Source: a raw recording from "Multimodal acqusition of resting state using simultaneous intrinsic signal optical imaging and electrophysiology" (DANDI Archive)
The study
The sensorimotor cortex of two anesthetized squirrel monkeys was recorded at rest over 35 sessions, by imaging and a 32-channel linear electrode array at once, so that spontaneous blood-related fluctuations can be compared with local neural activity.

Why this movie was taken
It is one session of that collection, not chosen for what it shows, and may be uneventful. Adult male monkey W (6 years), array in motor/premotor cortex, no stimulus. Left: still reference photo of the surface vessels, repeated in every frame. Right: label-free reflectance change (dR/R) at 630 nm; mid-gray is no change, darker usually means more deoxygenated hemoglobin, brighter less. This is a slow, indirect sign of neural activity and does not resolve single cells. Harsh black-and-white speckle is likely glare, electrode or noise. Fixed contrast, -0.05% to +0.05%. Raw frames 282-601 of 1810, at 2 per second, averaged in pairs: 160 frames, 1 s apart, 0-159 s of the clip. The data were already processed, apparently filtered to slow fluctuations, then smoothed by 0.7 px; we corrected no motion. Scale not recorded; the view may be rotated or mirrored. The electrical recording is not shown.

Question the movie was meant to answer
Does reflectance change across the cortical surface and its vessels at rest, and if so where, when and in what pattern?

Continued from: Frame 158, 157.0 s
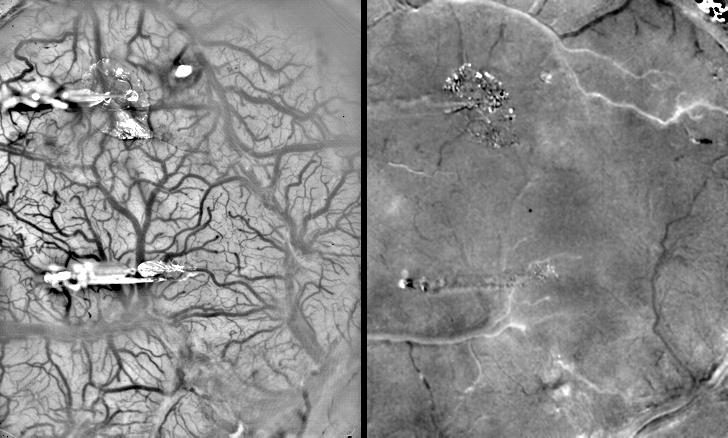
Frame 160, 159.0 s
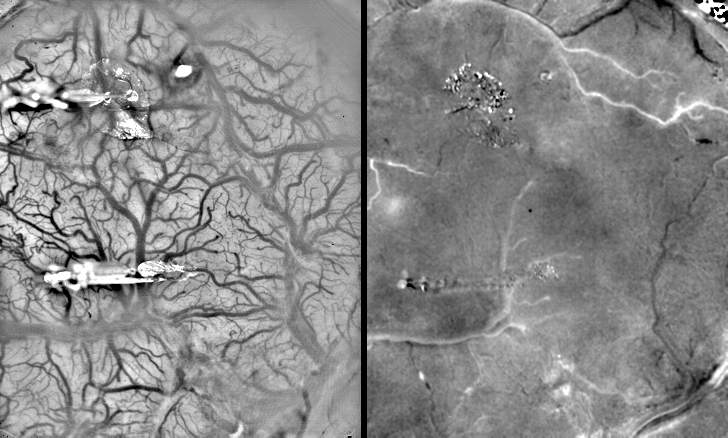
The last deoxygenated focus near the junction clears by 159 s, leaving a brighter patch beside it, so the reoxygenation that began after 152 s runs to completion within seconds. Renewed inflow still explains this best. One arm of the central tree brightens along its length from 157 s and joins the pale stream already running down the stem into the trunk, even though tissue between the lower probe and trunk darkens slightly.

The upstream end of the long vein brightens, and a limb joining it at the edge of the field appears by 158 s, while the recurrent pocket site beside them turns modestly brighter. This suggests locally shared inflow, but the three have not moved together consistently before. Beyond the trunk, the dark tributary fades while a bright stretch within it lengthens, perhaps paler blood from a side branch. One upper-margin branch blackens as the upper lateral vein stays bright.

The clip thus ends without synchrony: resting oxygenation here fluctuates territory by territory, with no consistent delay between tissue and vein. Any fluctuation shared by the whole field would be hidden, and the underlying neural activity cannot be judged from imaging alone.

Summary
Neurons and astrocytes consume oxygen while arterioles adjust supply; the deoxyhemoglobin left over darkens tissue at 630 nm, then leaves through surface veins. With no stimulus, this balance drifted territory by territory, as seen relative to the field average. At 0 s tissue beside the lower probe tip was deoxygenated, recovering by about 8 to 9 s. By 49 s that tissue was bright while tissue beyond the transverse trunk had darkened, partly reversing the opening pattern. Around 73 s most tissue neared baseline, yet large veins still carried strong, opposite phases. The long central vein alternated throughout: bright at 0 s, black at 49 s, bright at 73 s, black at 122 s, with irregular intervals. A tissue pocket beside it was dark at 0 s and deoxygenated again around 48–59, 110–118, 122–129 and 137–147 s; it was also strongly bright near 22, 85 and 133 s. Foci near the junction darkened until 152 s and cleared by 159 s. Veins sometimes trailed tissue by seconds, sometimes matched or preceded it. Inflow changes probably drive much of this, but oxygen use and blood volume were not separated.

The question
Yes: reflectance changes across both tissue and vessels at rest. The movie answers where, when and in what pattern clearly in outline, but only partly in detail. Tissue changes are broad and regional; the strongest, sharpest changes follow veins, often reversing within 2–10 s. Frames at 0–3 and 49 s show partial reversal (spatial correlation about -0.4 to -0.7); 73 and 122 s show the long vein and two tributaries beyond the trunk in opposite states; 159 s shows that territories remain out of step. No fixed rhythm or tissue-to-vein delay emerged. Three limits matter. Each frame averages almost zero, so changes shared by the whole cortex are hidden and opposite phases may be exaggerated. Nearly all the signal lies below 0.1 Hz, so filtering may shape apparent cycles; slow hemodynamic waves near 0.1 Hz confined to local regions are known in human cortex [PMC6099526]. Motion creates paired edges at times (around 12, 35 and 99 s). Neural causes cannot be judged here.

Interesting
1. Bright and dark streams ran side by side in the trunk (43–49, 115–119 s) and inside the long vein (65–68, 133–136 s). Poorly mixed venous blood could preserve each tributary's oxygenation. Moderate to good confidence: the tissue was nearly still at 43–49 and 115–119 s, so motion does not explain those. Test with motion correction, multiwavelength oximetry and dye injected into one tributary's territory.

2. One pocket beside the long vein repeatedly turned dark and bright. It could be a local vascular unit with unstable supply or fluctuating oxygen use. Recurrence at one site is fairly certain; the cause is not. Bright phases without a preceding dark one (22, 85 s) weaken an overshoot reading, and its smoothness and inconsistent link to nearby vessels leave a fixed optical contribution possible. Test by imaging flow and tissue oxygen there, with electrodes inside and outside the pocket.

3. The long vein sometimes changed in flow order (15–25, 62–64, 82–87, 144–149 s) but sometimes changed in its lower part first (68–70, 90–96, 126–128 s). At 131–136 s a dark side branch joined it at its bend and darkened the lower vein while the upstream part stayed bright, so vein color need not report adjacent tissue. Good confidence in timing and in this one mixing event, lower in side branches explaining the rest. Test by measuring branch flow and saturation with faster, unfiltered imaging.

